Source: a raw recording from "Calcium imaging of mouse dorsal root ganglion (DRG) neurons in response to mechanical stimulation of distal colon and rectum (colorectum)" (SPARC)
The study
The authors characterise how sensory neurons serving the colorectum respond to mechanical and chemical stimuli (acidic hypertonic solution, inflammatory soup), and where their cell bodies lie in thoracolumbar and lumbosacral DRG.

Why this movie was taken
It is one of many recordings made to find responding neurons ganglion by ganglion. It shows the S1 DRG of mouse 20201008 (saline group), live ex vivo and still connected to the colorectum, in widefield. VGLUT2 sensory neurons express GCaMP6f (brighter when calcium rises). The file name indicates graded colorectal distension (steps from 15 to 60 mmHg); onset times are not recorded. Only a small share of a ganglion's neurons serve the colon. Left: fluorescence as deposited, reduced in size. Right: the same field, aligned, showing each spot's rise over its baseline relative to its surroundings (black none, white 22%), lightly smoothed in space and time. The right panel hides field-wide changes; focus shifts, movement or debris can also light it up, and rings or crescents there during tissue shifts are probably dust. One frame in 7 of 1225 was kept (175), so brief events can be missed. No time stamps; complete recordings of this series last about 30 to 35 s. Scale not recorded. The recording was not chosen for its content and may be uneventful.

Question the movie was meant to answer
Do any neurons in this ganglion change their calcium signal during colorectal distension, and if so which, where and when?

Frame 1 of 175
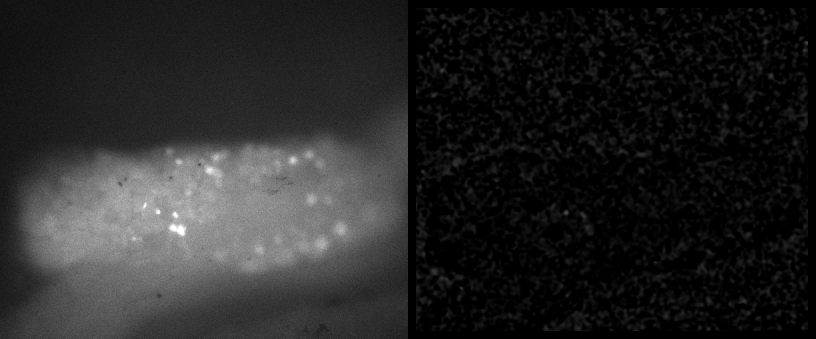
The S1 dorsal root ganglion holds the cell bodies of sensory neurons, each sending one axon branch to the periphery and one to the spinal cord. A few of them innervate the colorectum, probably mainly through the pelvic nerve. When distension stretches the gut wall, mechanosensitive endings there depolarise and fire. Spikes that invade the soma open voltage-gated calcium channels, and GCaMP6f brightens within a fraction of a second, then fades more slowly as calcium is pumped out and buffered. The soma therefore reports firing that began centimetres away, and graded pressure should separate low-threshold from high-threshold afferents.

For now the ganglion looks quiet. Round somata stand out along both margins and in a small, very bright cluster near the middle, over a diffuse glow from deeper, out-of-focus neurons. This steady brightness does not mean firing: it may reflect strong GCaMP expression, superficial position or, in the brightest small spots, possibly injured cells with persistently high calcium or autofluorescent material. The rise-over-baseline map shows only noise-level speckle, with faint specks close to the bright cluster that are too weak to call a response. One frame cannot reveal whether distension has begun.

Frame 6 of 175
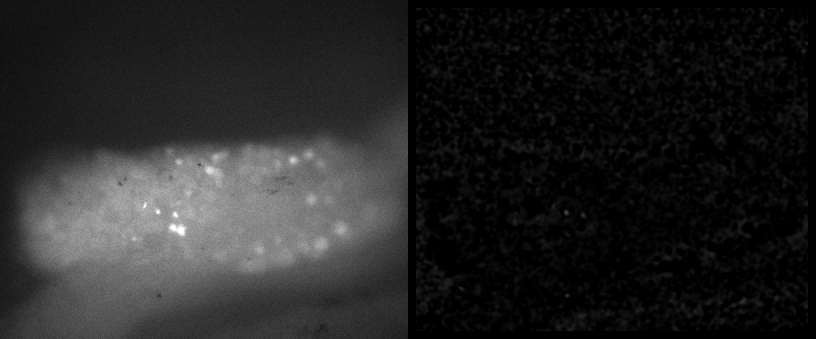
The ganglion stays quiet over roughly this first second. No soma along either margin or in the central cluster brightens, so no neuron shows the fast rise and slower decay that GCaMP6f would give after a burst of spikes. Either the distension has not reached the threshold of any colonic afferent with its soma in view, the stimulus has not started, or few such afferents lie in this focal plane.

Two or three faint specks beside the small, very bright cells in the middle persist in the rise-over-baseline map, but they neither grow nor fade. They are also smaller than the round somata at the margins. Steady firing could in principle hold calcium slightly raised, but a tiny misalignment of these intense spots is more likely. The steady level does give a useful resting reference: a real response should stand out by filling a whole soma and rising over several successive frames.

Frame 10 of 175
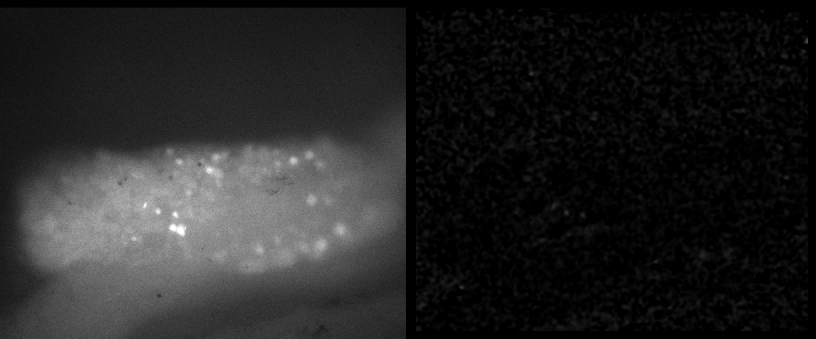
The colorectum probably enters its first pressure step in this interval. From about frame 8 a blank strip opens along the upper edge of the fluorescence image while the somata stay in place, as if the deposited recording had been shifted to compensate for a displaced ganglion. The ganglion is still tied to the gut through its nerve, so a filling colon would tug on it. In a second distension recording of the same ganglion the shift begins at the same frame, which valves run by a program would produce but bath flow, drift or spontaneous gut movement would not. No pressure trace confirms it.

The neurons have hardly reacted yet. The central somata hold their resting GCaMP6f level, and only two faint patches on the lower margin begin to rise, by 1 to 2 per cent, too little to call spiking. The faint specks beside the very bright central cells stay put and dim slightly, which gives no support to sustained firing there and fits residual misalignment. If this is the lowest pressure, most colonic afferents in focus are still below threshold or have only begun to fire.

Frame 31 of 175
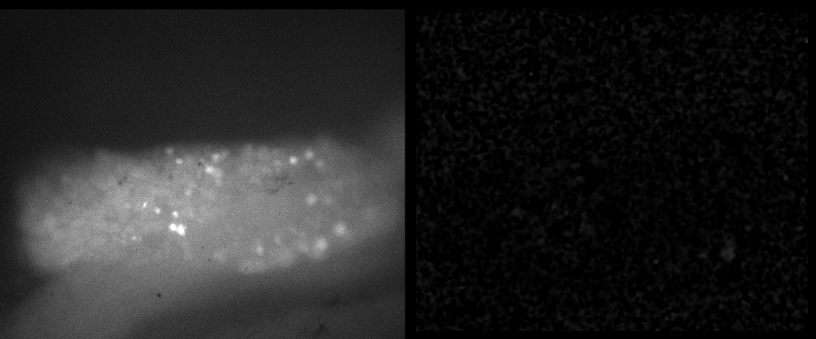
Two somata on the lower margin now show the first plausible calcium transients, probably in answer to the first pressure step. One is a dim cell against the outer edge of a large bright soma; the other lies a little along the margin. Both brighten within about a second of the displacement. The first gains roughly a tenth of its fluorescence, peaks for about a second and is back near rest by about frame 26, then brightens weakly again in the current frame. Its neighbour stays raised longer and fades only in the last half second or so.

The ganglion holds its displaced position throughout this rise and fall, so a simple shift cannot explain them, and their different time courses argue against a common tilt. Other marginal somata that brighten slightly hold a flat plateau while the tissue is displaced, as refocused cells would. Rapidly adapting, low-threshold stretch afferents firing at the start of the step would look like the pair, although local movement is not excluded.

A soma in the central group also gains about 5 per cent in the raw fluorescence over this period. That is no more than refocusing gives elsewhere, so it cannot be called a response.

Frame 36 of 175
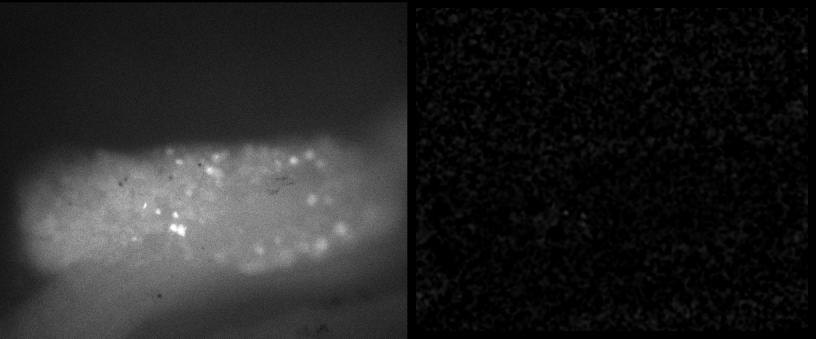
The lower-margin pair returns to rest as the first pressure step probably ends. At frame 32 the blank strip narrows sharply and the ganglion settles back towards its earlier position, about 24 frames after it was displaced, close to five seconds if each step lasts as long as in this method's published protocol (PMC6513768). The cell at the outer edge of the large bright soma gives a second, weaker rise around this return and sinks into the noise within about half a second. Its neighbour, already fading, declines with it.

The late rise coincides with the shift, so refocusing could account for it; a brief burst as the gut wall recoils is also possible. The main transients of the pair are not affected by this doubt, since they had faded while the ganglion was still held displaced. The tiny specks beside the very bright central cells strengthen slightly again as the tissue returns, so they follow position and are misalignment. No other soma responds clearly, so at this pressure few colonic afferents in focus fire strongly.

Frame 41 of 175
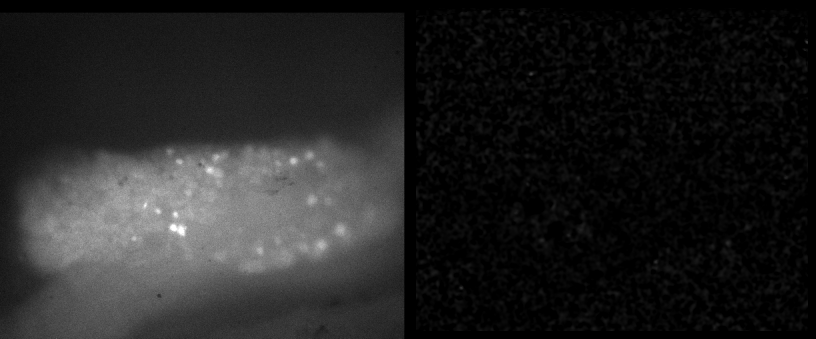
The ganglion stays quiet through the pause, then the second pressure step probably begins. The lower-margin pair remains at rest for most of this second, so its earlier transients did not turn into sustained firing. In the last two frames the blank strip reopens, wider than before, meaning the ganglion is displaced again. In the second recording of this ganglion this displacement also comes at the same frame, which favours programmed filling of the gut over bath flow or spontaneous contraction.

The specks beside the very bright central cells weaken with the shift, as expected of misalignment. At the outer edge of the large lower-margin soma a faint spot returns in the last frame, where the first transient was seen. It is still close to noise, and with the tissue just moving it cannot yet be told from refocusing. No central soma has clearly responded, though an afferent recruited by this step would need a fraction of a second to show it.

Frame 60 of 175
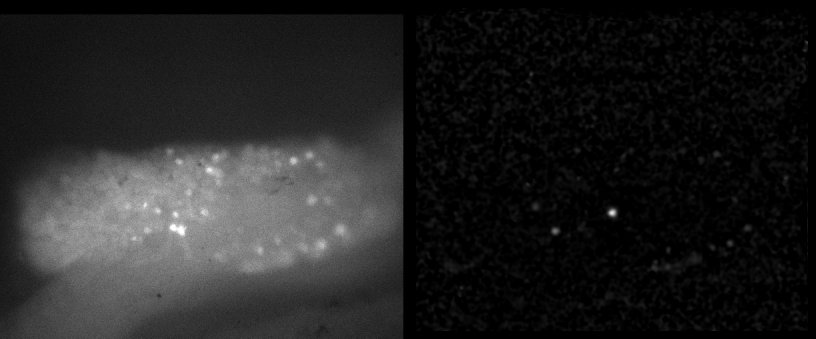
Three central sensory neurons now respond, probably to the second pressure step. A soma just beyond the very bright pair begins to brighten within about a second of the displacement, climbs steeply over the last two seconds and reaches about 23 per cent above rest, the strongest signal so far. A small soma on the other side of the pair climbs gradually from early in the step to about 17 per cent; it looks late on the rise map only because that map hides its first few per cent. A third, farther along, rises soon after the shift, fluctuates, and sits near 15 per cent.

These rises keep growing while the ganglion is held in one position, and filled somata brighten among steady neighbours, so spike-driven calcium entry is the likeliest cause. The gradual climbs suggest firing that continues through the step. Afferents silent or nearly so at the first pressure would fit a higher threshold.

The cell at the outer edge of the large lower-margin soma gives another brief transient, smaller than at the first step and gone within about a second, as a rapidly adapting ending could. Several other lower-margin somata brighten together with the shift and hold a plateau, which is displacement or refocusing.

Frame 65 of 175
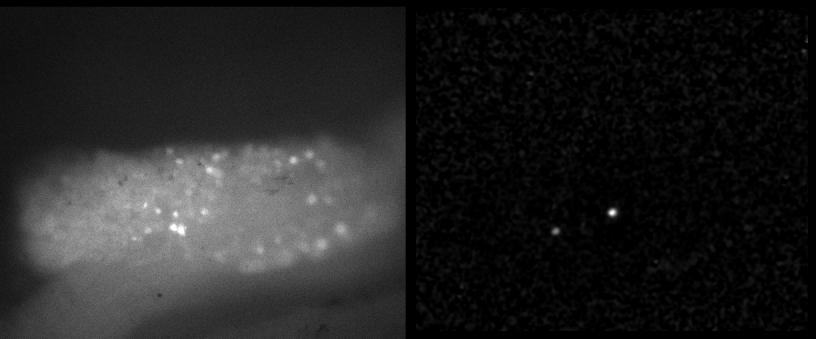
Two central neurons hold their calcium up to the end of the second pressure step. The strong soma levels off at its highest value so far, and the small soma on the other side of the very bright pair is still edging upward in the last frame. Continued spiking with entry balancing clearance is the likeliest cause, as expected of slowly adapting afferents under steady stretch. The map is near its ceiling at the strong soma, but the raw fluorescence shows the same plateau.

The third soma begins to fade a few frames before the others, while the ganglion is still held displaced, and is lost in the noise of the map by about the last frame. Its firing has probably slowed or stopped within the step, so it adapts faster than its neighbours. It had brightened by about 15 per cent in the raw fluorescence, so its response is credible.

In the last frame the ganglion shifts back, about five seconds after it was displaced, so the pressure has probably just been released. The lower-margin plateau dims with that shift, while both strong central signals survive it.

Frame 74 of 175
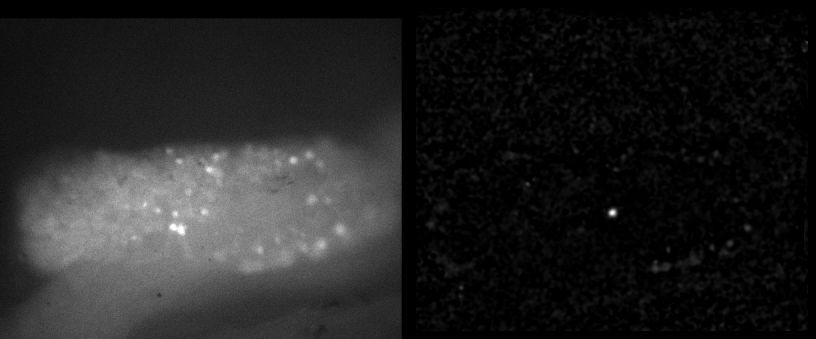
The central neurons part ways during the pause after the second step. The small soma starts to clear its calcium as soon as the ganglion has settled back and fades steadily to near rest over about one and a half seconds. The third soma is already lost on the map and finishes returning to rest in the raw fluorescence. The tissue lies still during these declines, so they probably reflect pumping and buffering after stretch was removed and spiking stopped. The fall also shows how fast these cells can clear calcium when unloaded.

The strong soma loses only about a quarter of its signal in the same pause. It either clears more slowly, having taken up more calcium, or keeps firing after the pressure falls. In the last two or three frames it brightens again as the ganglion is displaced once more, at the moment the third pressure step probably begins. Some of that rebound could be refocusing, since several lower-margin somata brighten together with the shift, so it need not all be new spiking.

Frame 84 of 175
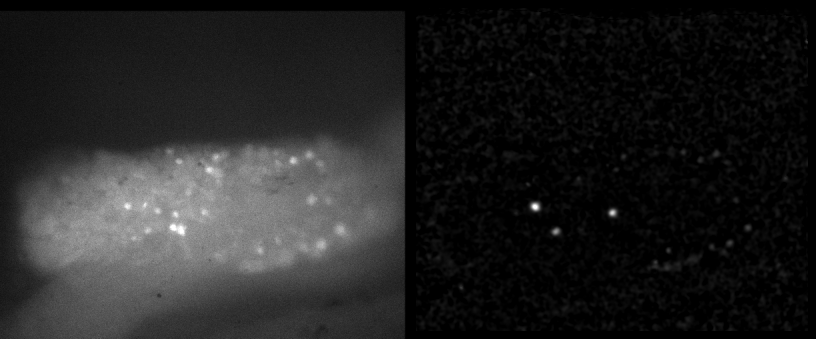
The same central neurons that fired in the previous step are driven again, probably by the third pressure step. The third soma, which gave only a weak response before, starts within about a fifth of a second of the displacement and within little more than a second is over 40 per cent above rest, among the brightest cells in the raw fluorescence. It then begins to fade. The small soma, which had cleared its calcium in the pause, starts climbing at the same time and is still rising. Each occupies the position it held before, so these are returning neurons, not new ones. A dense burst that adapts in one cell and steadier firing in the other are the likeliest causes.

Their rises begin with the shift, so refocusing may add a little, but they keep growing while the tissue is held still and far exceed the faint lower-margin glow, which only follows position. The strong soma peaks early in this interval and then declines, starting before the ganglion slips partly back in the last frames. Its firing has probably slowed, as in an adapting afferent.

Calcium cleared in the pause and regained at once on renewed displacement makes a distension response much more likely than independent spontaneous bursts, though no pressure trace proves it.

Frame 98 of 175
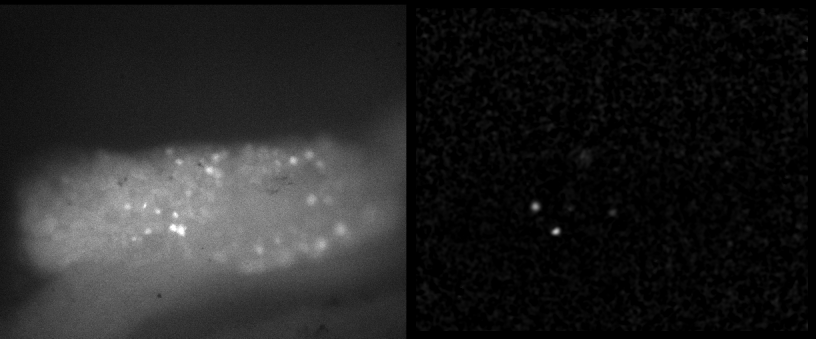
Three central neurons follow different courses through what is probably the rest of the third pressure step. The third soma loses more than half of its signal over about a second and a half, then recovers somewhat, so firing probably slows after its initial burst and then picks up again. The small soma overtakes it and levels off at a plateau, as expected if sustained spiking balances clearance. The strong soma fades steadily to about a fifth of its peak, with no rebound, so its firing has probably slowed further or stopped although the gut is still distended.

These opposing courses in nearby somata cannot come from one shared focus shift. Side by side they show a bursting, a sustained and a waning afferent under what is probably the same maintained stretch. Independent bursts remain possible, but all three were active in the second step too.

In the last two frames the ganglion shifts back, about five seconds after this step began, and the faint lower-margin glow disappears. A diffuse patch near the opposite margin appears around that return. It also brightened faintly when the ganglion lay near its starting position before, so it probably reflects movement or debris rather than recruitment.

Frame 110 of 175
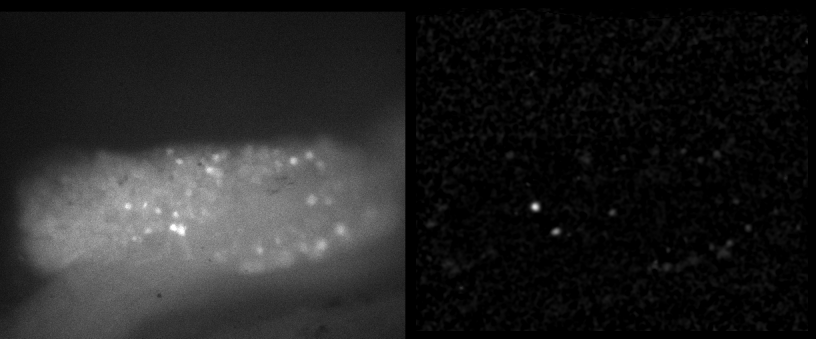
Two central neurons lose calcium in the pause and regain it as the fourth pressure step probably begins. Once the ganglion has settled back, the third soma falls over about a second and a half to a faint remnant, and the small soma loses about half of its signal. The displacement returns at about frame 105. The third soma then climbs steeply within less than a second to become the strongest signal on the map, and the small soma turns upward at almost the same moment, though more slowly.

Falling with release and rising with renewed displacement, as both did around the previous pause, is what stretch-driven spiking would produce. Refocusing may contribute to the first frames of the rise, since the lower-margin glow reappears with the shift, but the third soma keeps growing after the tissue stops moving.

The strong soma keeps only a weak signal and does not rise again with this step. If pressure is now at its highest, that cell is not simply encoding pressure; it may have adapted, become desensitised, or been driven by something else earlier.

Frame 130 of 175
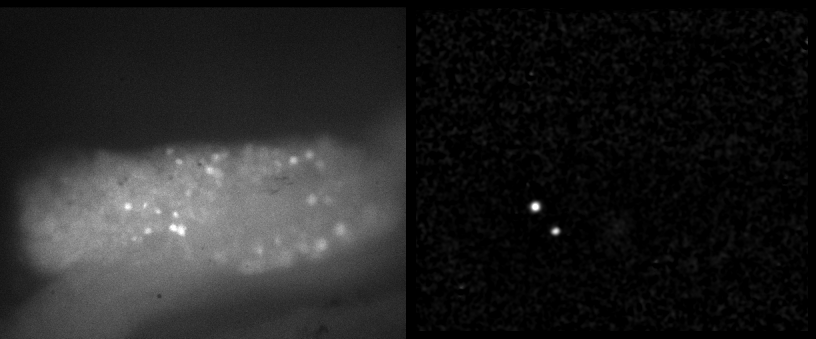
Two afferents fire on through what is probably the fourth and highest pressure step. The third soma climbs over about the first second and then stays high for the rest of the step, about 40 per cent above rest in the raw fluorescence; the map is near its ceiling there, but the raw signal also levels off. Unlike in the previous step, it does not fade after its initial burst. The small soma rises gradually throughout and is brightest at the end. Sustained spiking is the likeliest cause in both, as expected of slowly adapting afferents at high pressure.

In the last frames the ganglion shifts back, again about five seconds after it was displaced, so the pressure has probably just been released. Both signals persist while the lower-margin glow disappears, which makes refocusing an unlikely cause of either. The strong soma sinks into noise over about two seconds early in the step, so its calcium is essentially cleared and it plays no visible part at this pressure.

A faint, broad patch between these cells and the lower margin is too diffuse for a focused soma; out-of-focus activity, movement or debris could explain it.

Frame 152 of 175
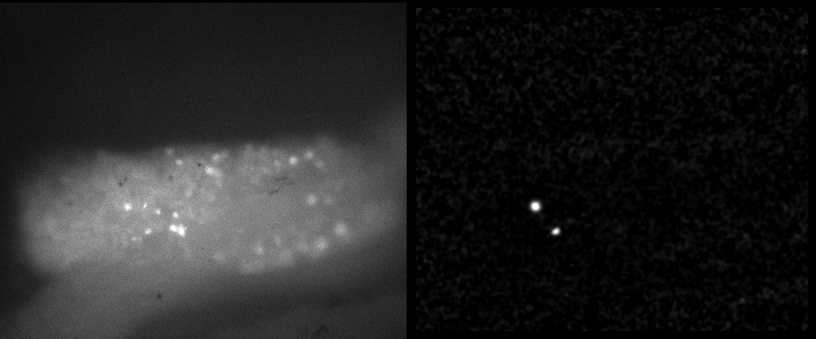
The two central neurons keep their calcium high after the gut has probably been emptied. The ganglion settles back towards its starting position at the start of this interval and stays there, with no further displacement. Yet the third soma remains 45 to 49 per cent above rest in the raw fluorescence. The small soma steps up as the tissue returns, dips partly over the next two seconds, and recovers by the end. Part of that step could be refocusing, but not the later changes, since the tissue then lies still.

After the previous steps both cells lost much of their calcium within about a second and a half, so slow GCaMP6f decay alone is unlikely to hold it up for more than four seconds now. Continued firing after the stimulus, an after-discharge, fits better. It could follow from sensitised endings, a gut wall that has not fully relaxed, or excitability left by the strongest stretch. A switch to spontaneous firing is also possible.

A small soma beside the very bright pair shows a weak, fluctuating rise of 2 or 3 per cent, away from the specks tied earlier to misalignment and with the tissue still; it is probably a weak response beginning. The broad patch near the lower margin is gone.

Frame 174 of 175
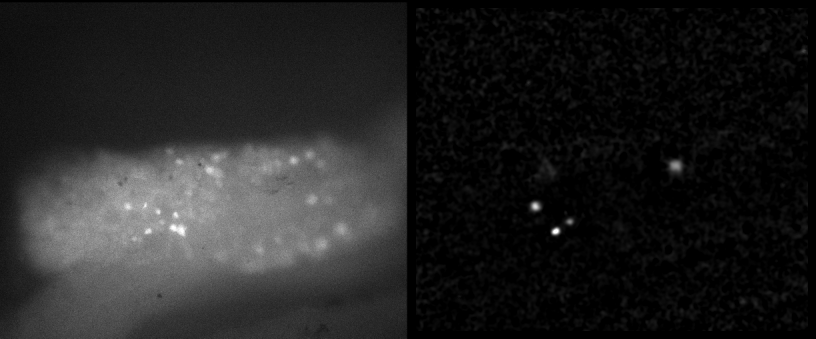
Activity spreads to two more neurons well after the last pressure step has probably ended, while the longest-firing cell begins to tire. The third soma fades gradually over about four seconds, from roughly 45 to 32 per cent above rest. It cleared much faster after earlier steps, so its spiking has probably tapered rather than stopped. The small soma rises a little further and holds, now the brightest on the map, so it probably still fires.

A soma near the upper margin, far from this group, starts to rise early in the interval, climbs over about three seconds to roughly 14 per cent and then nearly levels off. It is broader and softer than the central responders, as a deeper neuron would appear. The small cell beside the very bright pair also climbs steadily, to about 10 per cent.

The ganglion does not move, so refocusing is an unlikely cause. Nor can these late rises be direct recruitment by a pressure step, because the upper soma starts some five seconds after the last displacement ended. Delayed after-discharge, a later gut contraction, signals released in the ganglion or gut wall, or spontaneous activity could explain them. The faint irregular patch near the upper margin looks more like debris or movement.

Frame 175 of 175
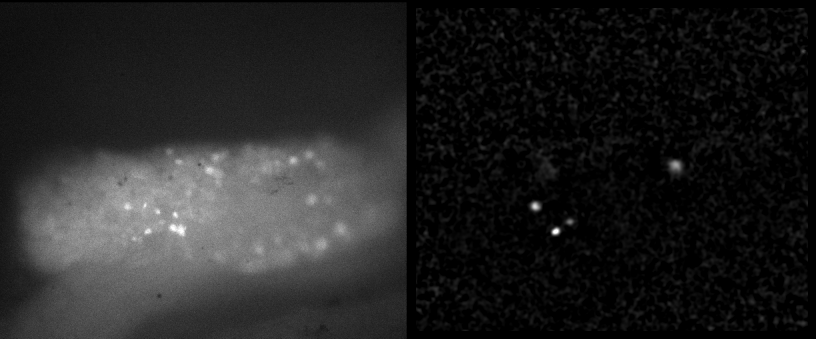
The recording ends with four somata still holding raised calcium: the two repeatedly driven central neurons, the small cell beside the very bright pair, and the softer soma near the upper margin. None changes beyond flicker in this last fraction of a second. The grain strengthens across the whole map, probably because less smoothing in time is possible at the end, so the small cell's slight dimming is not a decline. These cells are active some nine seconds after the last displacement of the ganglion ended. The two central neurons had cleared much of their calcium in the earlier pauses of under two seconds, so ongoing entry is more likely than slow clearance.

Overall, five neurons respond clearly: three in the central group from the second displacement onward, and two only after the fourth. Two lower-margin cells probably fire briefly at the first. The third and small somata repeatedly rise with displacement and fall with its release, which makes distension the likeliest driver of their firing. The late cells are not tied to any step.

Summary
Stretch-sensitive colonic endings send spikes to their somata in the ganglion, where calcium entry brightens GCaMP6f. The ganglion is displaced four times, at frames 8–32, 40–65, 73–97 and 105–129. These probably mark the four pressure steps, presumably 15, 30, 45 and 60 mmHg in that order. The displacements are equal in length, recur at the same frames in a second distension recording of this ganglion, and are absent from a fluid-flow recording of another mouse. In the published protocol each step lasts 5 s (PMC6513768), which makes a frame about 0.2 s. In step 1 two lower-margin cells brightened briefly and faded while the tissue was held displaced. In step 2 three central somata rose: a strong one, a small one and a third. After release the small and third cleared, while the strong one fell only partly. In step 3 the third rose within a second or so and then faded, the small one climbed to a plateau, and the strong one declined. Both the third and small somata fell in the next pause, rose again in step 4, and stayed high after it ended. From about 25 frames (5 s) after the last release a softer upper-margin soma rose, and a small cell beside the very bright pair grew. Four cells were still raised at the end.

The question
Yes. Five neurons clearly change their calcium signal, four around the very bright central pair and one near the upper margin; two lower-margin cells probably also respond, briefly, in steps 1 and 2. The third and small somata are the best candidates for distension-driven afferents, because they rise with displacement and fall on release around both later pauses. Clear responses from step 2 onward suggest higher-threshold afferents; the third soma's gain of about 5% in step 1 could be refocusing. The strong soma starts in step 2 but ignores step 4, so its drive is less certain. The second recording shows signals at the matching positions of three cells: the lower-margin edge cell fires at the start of every step, the third soma peaks late in step 4, and the strong soma peaks just after it. That supports real, repeatable activity, though not identical timing. The two latest cells begin after the last release, so no step recruited them directly. There is no pressure trace, so step timing is inferred from tissue movement.

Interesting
1. Firing outlasts the stimulus. The third and small somata cleared much of their calcium within about 1.5 s in earlier pauses, yet stay high for 9 s after the last step, and new cells join late. I am fairly sure of the pattern, unsure of the cause: after-discharge, incomplete relaxation of the gut, sensitisation or spontaneous activity. Record pressure and gut diameter with imaging, vary the rest time, and give the highest step first. This group's published bath already contained nifedipine (PMC6513768), and stretch-evoked firing of rectal afferent endings persists in nifedipine (PMC3791392), so contraction may not be needed; check the bath used here.

2. Most responders lie close together. Colonic afferents may cluster here, or neighbours may excite each other through satellite glia. In L6, high-threshold afferents cluster caudally (PMC6513768); in young adult mice no dye coupling from neurons was found (PMC9916822), which makes coupling less likely in a healthy ganglion. Low to moderate confidence, since there are few cells. Trace from the colon to test clustering, and block gap junctions during repeated steps to test coupling.

3. The clearest responders were dim at rest, while the brightest somata showed none. Bright cells could be injured, autofluorescent or already high in calcium, but the very bright pair is clipped in this display, so a rise there could be hidden. Repeat at lower exposure, depolarise all neurons with high potassium, and stain for ATF3.

